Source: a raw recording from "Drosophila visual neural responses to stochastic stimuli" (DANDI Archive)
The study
The authors image neurons of the motion-detection circuit in the optic lobe of living Drosophila viewing visual stimuli. They alter ion channel expression in single cell types to ask how the timing of excitatory and inhibitory inputs to the direction-selective T4 and T5 cells relates to the speed tuning of motion detection.

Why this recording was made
It is one of many in the collection, here a control female with no manipulation listed (Mi4_GC6f); other files include flies with RNAi against the calcium channel cacophony in Mi4. Mi4 neurons, inhibitory medulla inputs to T4, carry GCaMP6f (brighter when calcium rises; 930 nm excitation). One greyscale fluorescence panel. The clip is an excerpt, not chosen for its content: raw frames 4629-5408 of 11369, averaged in fours to 195 frames, 0 to 59.69 s at the stated 13 Hz (a series header says 3 Hz, taken to be an error). Averaging hides faster changes. Contrast is fixed, with 1 px smoothing and 2x enlargement; frames appear already motion-corrected, which can leave black margins or jumps. Orientation may be rotated or mirrored; no scale. The session used visual stimuli, but their identity and timing in this clip are not stored. Horizontal stripes or uniform flicker are probably stray stimulus light.

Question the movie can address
Does Mi4 fluorescence change over this minute and, if so, where, when and how uniformly across the labelled tissue?

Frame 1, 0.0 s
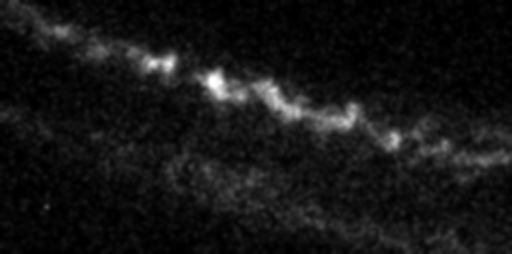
Mi4 neurons repeat once per visual column in the fly's medulla, each running through the layers and releasing GABA onto T4 dendrites in the innermost layer, M10. In other recordings they depolarize to brightening with slow, sustained responses. On each T4 dendrite, Mi4 contacts are offset from the excitatory Mi1 and Tm3 inputs, so inhibition with its own delay helps suppress motion in the wrong direction. Calcium entering through cacophony channels normally supports transmitter release, which is why other flies in the collection have it knocked down; this control shows Mi4 with its channels intact. The question is when, where and how uniformly calcium changes.

Here the Mi4 arbors form a beaded band crossing the field, with clumps separated by dimmer gaps, as expected of neighbouring columnar processes cut by one optical plane. This is probably the M10 terminal layer, though nothing in the frame confirms it. A fainter, diffuse band running roughly parallel could be another Mi4 arbor layer, or processes partly out of focus.

GCaMP6f is brightest in the middle of the main band and weaker toward both ends. One frame cannot tell whether those arbors hold more calcium, more indicator or more membrane in focus, so this serves only as a starting level.

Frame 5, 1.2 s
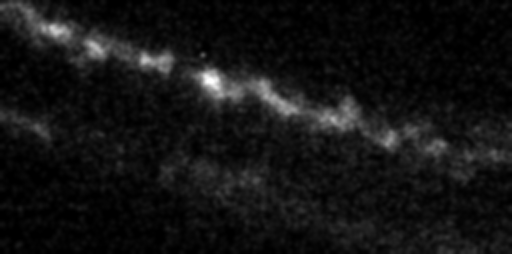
The Mi4 columns separate into two groups whose fluorescence moves in opposite directions. At one end of the main band, the end clump and its neighbour brighten steadily from the first half second, by about half or more within 1.2 s, and the nearby part of the second band rises with them. Over the same second, arbors from the clump before the central gap outward lose roughly a sixth of their signal, the outermost far process more, and the middle of the second band fades too.

This suits local, columnar responses: Mi4 cells at the near end are probably admitting calcium in both of their arbor layers, perhaps as their part of the visual field changes, while calcium falls in the rest. GCaMP6f is fast enough to follow either.

The tissue also slides a little, and some outlines alter. Once that slide is allowed for, the clumps keep their places and most of their shapes while their brightness changes, which favours calcium. A slight tilt could still add to it, since no calcium-independent marker is present.

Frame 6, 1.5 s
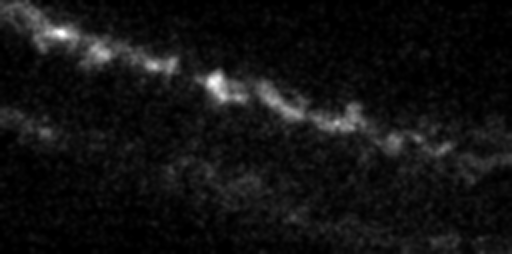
The brain jolts within about 0.3 s, sliding the whole Mi4 row mainly along its own length, and this explains the altered outlines. The brightest central clump grows narrower and more angular, a thin extension beside it comes into view and a clearer gap opens before the next stretch. Arbors cannot remodel this quickly across many columns, whereas muscle contraction or gut movement could shift which branches lie in focus.

The opposite changes seen so far nevertheless continue through the jolt. The end clump brightens by about another fifth, while the clump before the gap, the stretches beyond the central clump and the far arbors dim further by roughly 10 to 25%. A sideways slide alone would not raise one group of columns and lower the other, so calcium probably continues to rise at the near end and to fall elsewhere. A tilt accompanying the slide could mimic this over a single step, so the trend across several moments is the better guide.

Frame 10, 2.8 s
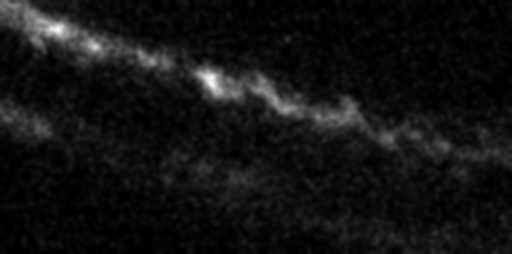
The near-end Mi4 arbors complete a large, lasting rise while the rest of the row falls. By 2.8 s the end clump is more than two and a half times as bright as at the start and the columns beyond it have risen as far, while the nearby second-band patch has more than doubled. The neighbour clump peaks at 2.5 s and slips back slightly. From the clump before the gap outward the signal keeps dropping, and the far clump has lost nearly half its starting brightness.

A rise spread over about two seconds and shared by both arbor layers is what calcium accumulating in slowly responding Mi4 cells could produce. The simultaneous loss elsewhere could be calcium clearing as those columns lose their drive.

The row also slides back along its length by 2.8 s, softening the clumps and partly filling the gap beside the central clump. Movement adds flicker from moment to moment, but it is brief and irregular, unlike the steady divergence of the two groups.

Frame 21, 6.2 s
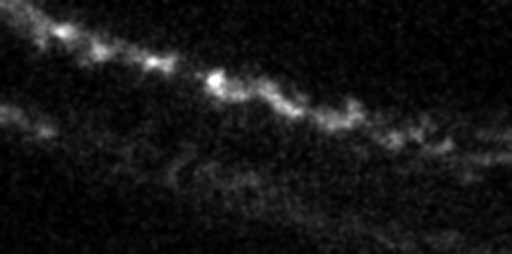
The Mi4 columns hold their divided state for about three seconds, then switch almost at once. Until 5.8 s the near-end clumps and the nearby second-band patch keep a high plateau, while the far arbors and the middle of the second band sink to their lowest levels so far. In the next 0.3 s every arbor from the clump before the gap outward brightens: that clump and the stretches by about a third to a half, the far clump roughly twofold. The near-end clumps begin to fall in the same step.

A plateau followed by a synchronous, opposite switch suits a change in the visual stimulus, depolarizing Mi4 cells in most columns and withdrawing or suppressing drive at the near end. The columns largely keep their places and shapes, so calcium is the likelier main cause. The opposite signs also make laser power or stray light over the whole field an unlikely explanation. The far arbors turn crisper and the central clump rounder, so some refocusing probably accompanies the switch.

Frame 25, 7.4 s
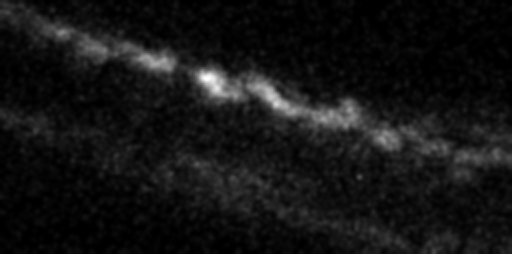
The switch completes within about another 0.6 s and then holds. The near-end Mi4 clumps drop by 6.5 to 6.8 s to roughly half to two thirds of their plateau, the nearby second-band patch falls with them, and the end clump is lower still at 7.4 s. From the clump before the gap outward, the arbors reach their new high level by about 6.5 to 7.1 s and stay there, with the middle of the second band raised too.

Calcium clearing from both arbor layers of the near-end cells would produce the paired dimming. The held level elsewhere resembles the sustained response reported for Mi4, so most of these columns probably remain depolarized. The dividing line lies between the neighbour clump and the clump before the gap, so columns on either side receive opposite drive.

At 7.4 s the row slides slightly and softens, and the clump before the gap blurs into a streak. That is brain movement laid over the response: it changes outlines without undoing either group's level.

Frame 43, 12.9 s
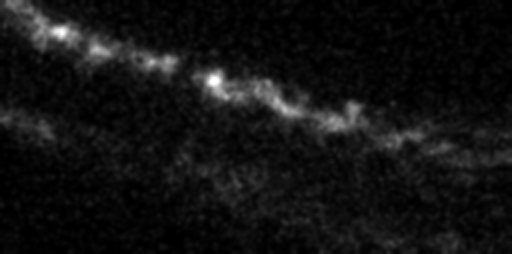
The near-end Mi4 columns brighten again after about five seconds at a low, fairly steady level, and the rest of the row gives up its raised level. The end clump and its neighbour stay dim through 11.7 s, step up at 12.0 s and keep rising to 12.9 s, with the spot in the nearby second band. At 12.0 s the arbors beyond the central clump are still bright; they then fall over the next 0.6 to 0.9 s, together with the middle of the second band.

The near end therefore leads slightly, and neither change is as abrupt as the switch at 6.2 s. Calcium building up slowly in the near-end cells while it drains from the others would give this order, as would a stimulus change whose effect ends gradually.

The clumps stay in place as they change, though the far clump thins towards a streak, so minor refocusing may contribute. The central clump and the one before the gap fall with the far arbors, so they belong to the far group.

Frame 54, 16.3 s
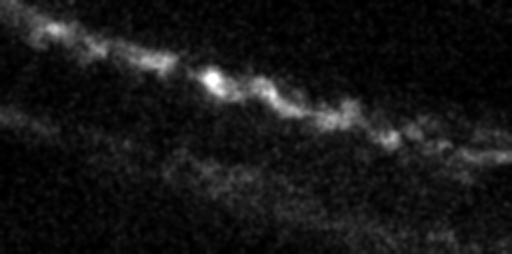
The near-end Mi4 arbors hold a plateau, still creeping upward to about 15 s, then switch at 16.3 s together with the rest of the row. In a single 0.3 s step the end clump loses nearly a third of its brightness and the nearby second-band spot almost half, while the stretches beyond the gap rise by about a quarter and the outermost far process doubles into a crisp line.

This repeats the switch at 6.2 s in direction, place and speed, about ten seconds later. Calcium entering most columns as it leaves the near-end ones fits both, and a stimulus that returns on a fixed schedule would explain the repeat. Both arbor layers obey the same division along the row, which suits whole columns responding.

Outlines alter too: the clump before the gap merges into a fuller streak and the central clump broadens. Movement therefore accompanies the step, but the clumps otherwise keep their places, so tilt alone is a weaker explanation than calcium.

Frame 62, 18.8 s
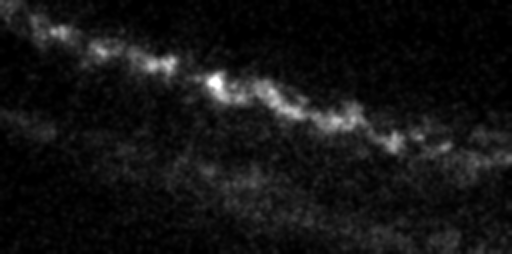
Mi4 arbors complete the switch by 16.6 s and then hold, with no further calcium change that lasts or spreads. The clumps at the once-bright end stay low, the nearby second-band spot does not return, and arbors from the clump before the gap outward keep their raised level.

What does change is fine structure. The clump before the gap resolves into two spots by 16.6 s, softens at 17.5 s and is paired again at 18.8 s, while the central clump's side branch opens into a loop. The outermost far process fades from a crisp line to a diffuse patch, even as small spots just before it stay sharp. Slight focus shifts probably explain most of this, and they leave the level of each group nearly unchanged.

The end columns have now alternated between high and low levels every four to six seconds. A repeating stimulus or rhythmic body movement could set that pace; another rise around 20 to 22 s would support a rhythm without saying which.

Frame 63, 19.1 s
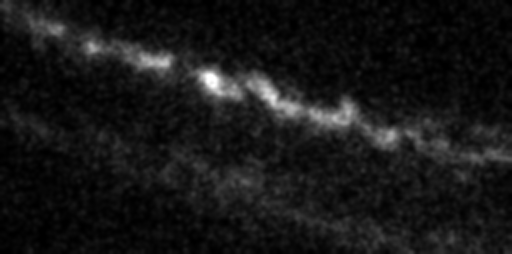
The brain shifts again, and this accounts for most of the change in the Mi4 arbors within these 0.3 s. The row moves together by a small step along its own length, and outlines change across many columns at once: the paired spots before the gap fuse into a streak, the central clump's looped side branch closes into a short stub, and the outermost far process turns from a diffuse patch back into a thin line.

The central clump's bright core becomes rounder and fuller. Calcium entering that one column could do this, but the core changes shape in the same step as its neighbours, so more of the arbor coming into focus is the likelier cause.

The end clumps stay low or dim slightly, and the nearby second band remains faint, so the rise that would support a rhythm has not begun. The returning streak and crisp far process resemble 16.3 s, which fits the brain revisiting similar positions.

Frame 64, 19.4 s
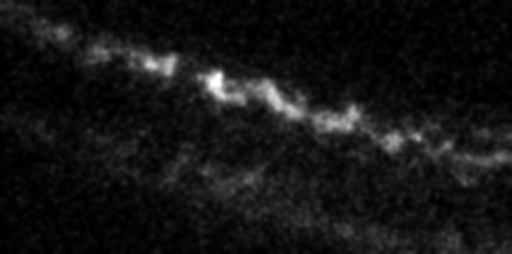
The brain moves back, returning the Mi4 row almost exactly to where it lay at 18.8 s and bringing different parts of each arbor into focus. The central clump's round core becomes angular and joins its side branch as a bent process. Beyond it, the continuous stretch separates into two crisper segments, and the streak before the gap gains an upturned tip. No arbor could grow or retract like this across so many columns in 0.3 s. The rounder central core at 19.1 s was therefore probably a passing focus effect, as suspected, and not calcium entering one column.

The two end clumps become dimmer and more diffuse, losing about a quarter of their signal, while the stretches beyond the central clump keep their level. Calcium could be falling in the end columns, but over a single step their loss of outline favours defocus. This shows how much movement alone can do here: it reshapes arbors and flickers the near end, without switching the whole row. The near-end rise that would support a rhythm has still not begun.

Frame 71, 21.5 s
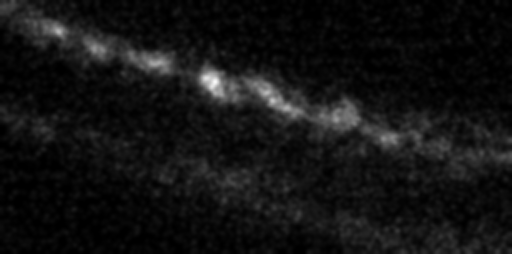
The Mi4 columns begin to switch back at 21.5 s, close to when a rhythm would predict. The near end stays low through 21.2 s; in the next 0.3 s the end clump rises by about a third and the spot in the nearby second band strengthens. In the same step every arbor from the clump before the gap outward loses about a tenth or more, the central clump included. The earlier rise came at about 12.0 s, and the falls at about 6.2 and 16.3 s, so both recur nearly ten seconds apart.

Such regularity makes random brain drift unlikely and fits a repeating stimulus. Calcium starting to enter the near-end cells as it leaves the others is the likelier reading, because the clumps largely stay in place.

Movement is present as well: the row slides slightly, the clump before the gap loses its upturned tip and the far arbors blur. A stimulus could make the fly move, coupling the two in time, though barely two cycles have passed. A raised near end until about 26 s would extend the pattern.

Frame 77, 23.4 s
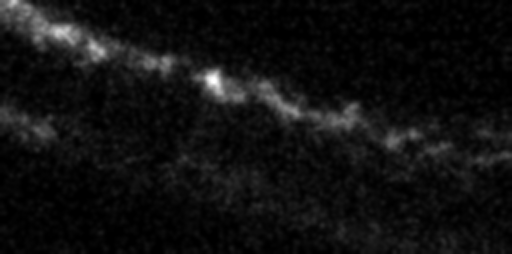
The near-end Mi4 columns finish brightening over the next second and hold that level at 23.4 s. The end clump gains about 70%, the columns beyond it more than double, and the faint spot in the nearby second band becomes a distinct patch by 22.2 s. The rest of the row goes the other way over the same time: the clump before the gap, the stretches beyond the central clump, the far arbors and the middle of the second band lose about a quarter to a third.

This graded change in both arbor layers suits Mi4 cells depolarizing slowly and admitting calcium at the near end, while calcium clears elsewhere. It is slower than the abrupt switches at 6.2 and 16.3 s, which reads more naturally as a response building up or wearing off than as a jolt of the brain.

The end clump broadens as the columns beyond it light up, and the far arbors thin to crisper lines as they dim, so some refocusing may contribute. The central clump dims only slightly, partly because its core lies near the top of the display range, but it moves with the far group.

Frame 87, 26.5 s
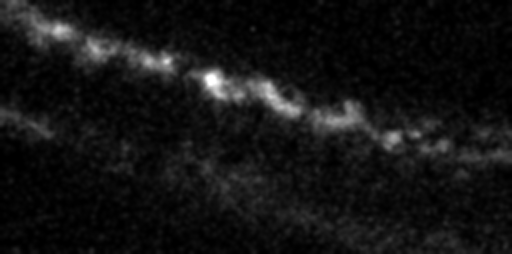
The near-end Mi4 arbors hold their raised level to 25.8 s, then begin to fall by 26.5 s as arbors across the rest of the row come up. Plateau and fall both arrive about ten seconds after those of the previous cycle, strengthening the case for a timed driver. The fall is only partial so far: the end clump is still clear, while the columns beyond it have lost about a quarter. Meanwhile the stretches beyond the central clump, the far arbors and the middle of the second band brighten.

The clump before the gap recovers part of its brightness earlier, from about 24.3 s, so the columns bordering the near group do not wait for the main switch. Local calcium changes or a stimulus reaching those columns first could do this; a single tilt of the whole row would not obviously pick them out.

Some outlines change at the switch. A small loop of process appears beside the stretch beyond the central clump, and Mi4 arbors would not form one in 0.6 s, so movement contributes detail. The clumps otherwise stay in place, which leaves calcium as the likelier source of the exchange.

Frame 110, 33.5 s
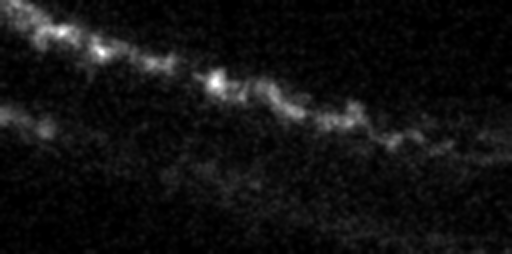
The near-end Mi4 columns complete their fall by about 26.8 s, stay low for over four seconds and rise again between 31.1 and 32.3 s, about ten seconds after the rises near 12 and 21.5 s. A timed driver now looks likely. Within the low phase the end clump wavers, lowest at 28.9 s when much of the row also softens and partly recovered by 30.2 s as outlines sharpen; that is probably refocusing. The later rise is different: it is larger, it lasts, and the second-band patch returns with it.

The rest of the row falls in turn and not all at once. The clump before the gap, the central clump and the stretch beyond it drop by about 31.7 to 32.0 s, whereas the far clump stays bright until 32.3 s and then fades over half a second or more.

A single rocking of the brain should move all columns together, so this staggering suits calcium draining at different times along the row, or a stimulus edge passing across it. Small focus changes still add flicker to both groups.

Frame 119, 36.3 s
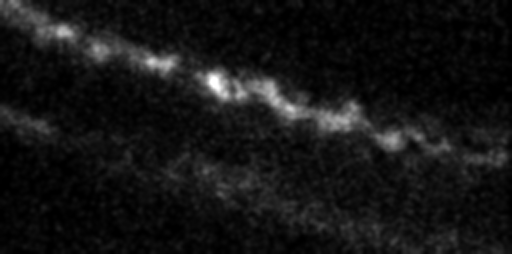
The near-end Mi4 columns fall at 36.0 to 36.3 s, as the ten-second pattern predicts, while arbors from the clump before the gap outward brighten. Falls now recur near 6.2, 16.3, 26.5 and 36.3 s. Such even spacing is more clocklike than most body movements, so a timed visual stimulus is probably the driver.

The two groups do not change as rigid units. The stretches beyond the central clump and the far arbors already rise partway at about 35.1 s, a second before the main step, when the end clump is still at its plateau; it dims abruptly only after 35.7 s. The neighbour clump softens gradually from 33.5 s. A tilt should alter both ends together, so these separate timings favour calcium entering and leaving different columns at slightly different moments.

A full-field light step acting only through each cell's receptive-field centre should drive all Mi4 columns the same way. Opposite signs therefore suggest a patterned stimulus, or near-end columns dominated by an inhibitory surround. Minor refocusing still accompanies the last step.

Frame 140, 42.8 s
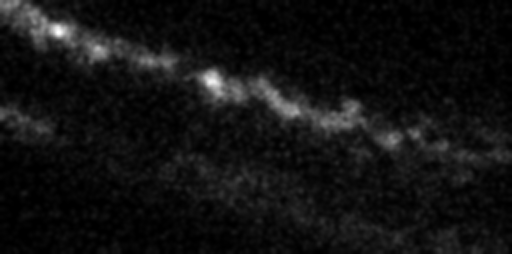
The Mi4 columns complete another cycle, with a near-end rise about ten seconds after those near 12, 21.5 and 31.5 s. The fall begun at 36 s finishes by about 37.5 s and the near end is lowest around 38.5 s. The neighbour clump and second-band patch begin to recover by 40.6 s, and the end clump and the columns beyond it brighten most between 40.9 and 42.5 s. A timed driver is now well supported.

The near end leads: it passes half its rise by about 41.3 s, whereas the stretches and far arbors hold their level until 41.8 s and pass half their fall at about 42.5 s. A rigid tilt would exchange brightness at both ends simultaneously, so a lag of about a second argues for calcium rising in one group of columns before it drains from the other. Slow clearance after a sustained Mi4 response could supply that delay.

The central clump and the one before the gap dim with the far arbors, so the division lies on the near side of the gap and the central clump is not a pivot.

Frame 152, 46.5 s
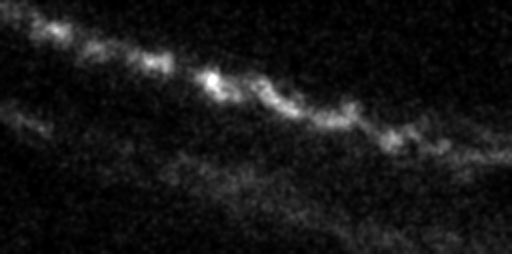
The Mi4 columns switch abruptly at 46.2 to 46.5 s, again about ten seconds after the last switch (near 6.2, 16.3, 26.5 and 36.3 s), so a timed driver is strongly supported. The end clump and its neighbour hold their plateau until then, although the columns beyond the end clump have been fading from about 44 s. Within 0.6 s of 45.8 s the near-end clumps dim by about a fifth, while the clump before the gap gains about a third, the far clump about half, and the middle of the second band brightens.

Calcium entering most Mi4 cells while those near the end are suppressed, perhaps by a stimulus in their surround, would give this pattern. The switch into this state is again faster than the return at 41 to 43 s. A quick onset and a slow decay are expected of a stimulus-driven calcium response, with GCaMP6f adding to the slow decay.

The end clump broadens and the second-band patch thins to a streak, so some movement comes with the switch. Most clumps nevertheless change brightness in place, and tilt is no longer needed as the main explanation.

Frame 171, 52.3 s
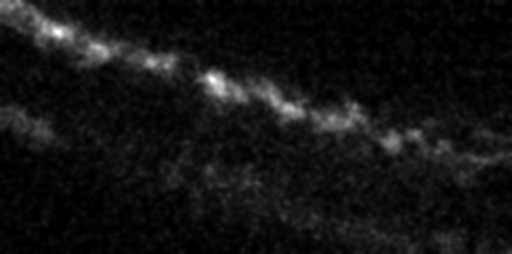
The near-end Mi4 columns finish their fall and rise a fifth time within the clip, about ten seconds after the previous rise, so the timed driver persists. The end clump, its neighbour and the nearby second-band streak are weakest and most blurred at 47.4 s. They waver through the low phase, partly recovered at 49.2 s, with the neighbour softer again at 50.5 s, and then climb from about 51.1 s to a plateau by 52.6 s.

The wavering coincides with brief slides and blurs of the row and is probably movement. The later rise is sustained and shared by both arbor layers, and the rest of the row answers it: the clump before the gap, the stretches and the far arbors lose about a third of their signal between 51 and 53 s, slightly after the near end begins to rise. Calcium building up in one set of columns and draining from the other remains the better account.

The central clump stays the brightest but dims by over a tenth with the far group, so no column outside the near end shares the rise.

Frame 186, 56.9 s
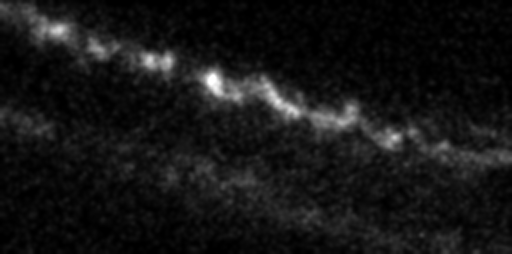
The Mi4 columns switch again between 56.0 and 56.9 s, a sixth time at the ten-second spacing, as a timed stimulus would predict. Beforehand the near-end clumps hold their plateau while the far clump sinks and the outermost far process almost disappears. At 56.3 s, in a single 0.3 s step, every arbor from the clump before the gap outward jumps together: the central clump by about a quarter, the stretches by nearly a half and the far clump almost twofold, with the middle of the second band.

The near end responds more slowly. The columns beyond the end clump drop in that first step, but the end clump, its neighbour and the second-band patch decline gradually and are still falling at 56.9 s. One tilt would not raise one group within 0.3 s and lower the other over a second, so calcium entering most columns, followed by suppression of the near-end cells, is the likelier sequence. Inhibition from the surround would naturally follow the excitation.

The clump before the gap splits into two spots, so slight refocusing is still involved. Which stimulus feature drives the switch cannot be told without its timing.

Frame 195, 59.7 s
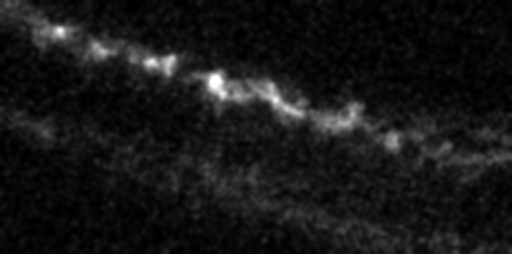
The Mi4 columns finish the switch while the brain jolts. At 57.2 s the whole row smears, merging the paired spots before the gap and hiding the branches of the stretch beyond the central clump; most outlines return by 57.8 s, soften at 58.5 s and are crisp again from 58.8 s. The near-end clumps reach their low at 57.5 s, about half their plateau, while arbors from the clump before the gap outward stay high. Movement probably accompanies the timed driver, but each group keeps its level after the outlines return.

From 58.5 s the end clump and its neighbour regain about half of what they lost, while the columns beyond the end clump stay low and the rest of the row stays bright. Similar partial recoveries came in earlier low phases, so this is probably refocusing or a weak local signal and not the next rise.

Over the minute, Mi4 fluorescence alternates between near and far columns about every ten seconds, with the same boundary each time. Calcium probably drives most of this, with movement adding flicker and reshaping.

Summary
Mi4 neurons repeat once per visual column and release GABA onto the base of T4 dendrites, helping suppress responses to motion in the wrong direction (PMC5435463). Depolarization opens calcium channels, calcium supports transmitter release, and GCaMP6f brightens. In other recordings Mi4 responds to brightening with sustained signals.

Here Mi4 arbors form a beaded main row, probably in M10, and a fainter second band joined to it by fine columnar processes. The columns split into two groups that alternate with a period of ten seconds. Near-end columns rose around 1.2, 12.4, 22.0, 31.5, 41.3 and 51.4 s and fell around 6.2, 16.3, 26.4, 36.2, 46.3 and 56.3 s; all other columns, the central clump included, did the opposite. Averaged over cycles, the near-end clumps fell to about half to two thirds of their high level, while the rest rose by about a third, the far clump by more than half. The central clump rose least, partly because its core lies near the top of the display range.

The brain also jolted repeatedly, as at 1.5, 19.1–19.4 and 57.2 s, reshaping arbors within 0.3 s. These jolts were brief and irregular, and the sideways position of the row carried no ten-second rhythm.

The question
Answered for fluorescence, and probably for calcium. Mi4 fluorescence changes every cycle, in opposite directions in two groups of columns. The boundary lies between the neighbour clump and the clump before the gap, and crosses both bands roughly parallel to the columnar processes, as expected if whole visual columns share a response. Comparing 4.9 with 8.3 s, or 56.0 with 57.8 s, shows the two states.

Three findings favour calcium over tilt. Clumps keep nearly the same place and shape in the two states although their brightness changes up to about twofold. Near and far columns sometimes change up to a second apart. The tissue-free background barely changes, so stray stimulus light is not the cause. Movement does make the near end flicker by roughly a tenth or more, and without a calcium-independent marker a small axial contribution cannot be excluded. The stimulus remains unknown.

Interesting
1. The ten-second period is very regular, and a similar rhythm appears in another fly of the collection, one with cacophony knocked down, so a programmed stimulus is probably the source. I am confident of the period and fairly confident of the cause. Record stimulus timing with each frame, and repeat in darkness.

2. Near-end columns mirror the rest, falling quickly when the others rise quickly and recovering slowly when they decay slowly. Near columns merely seeing the reverse of the same pattern should show a quick rise of their own. The mirror shape suits suppression by an inhibitory surround, perhaps in columns looking beyond the stimulated region; I hold this moderately. Antagonistic surrounds are known in the related OFF-pathway cells Tm9 and CT1 (PMC8371135). Map Mi4 receptive fields with local flashes and vary stimulus size.

3. The switch towards the far columns usually takes about half a second, the return about twice as long. GCaMP6f decay, slow Mi4 dynamics or a gradual stimulus could each explain this. Co-express a calcium-insensitive red marker to remove movement, and compare voltage with calcium at light onset and offset, in controls and in cacophony-knockdown flies.

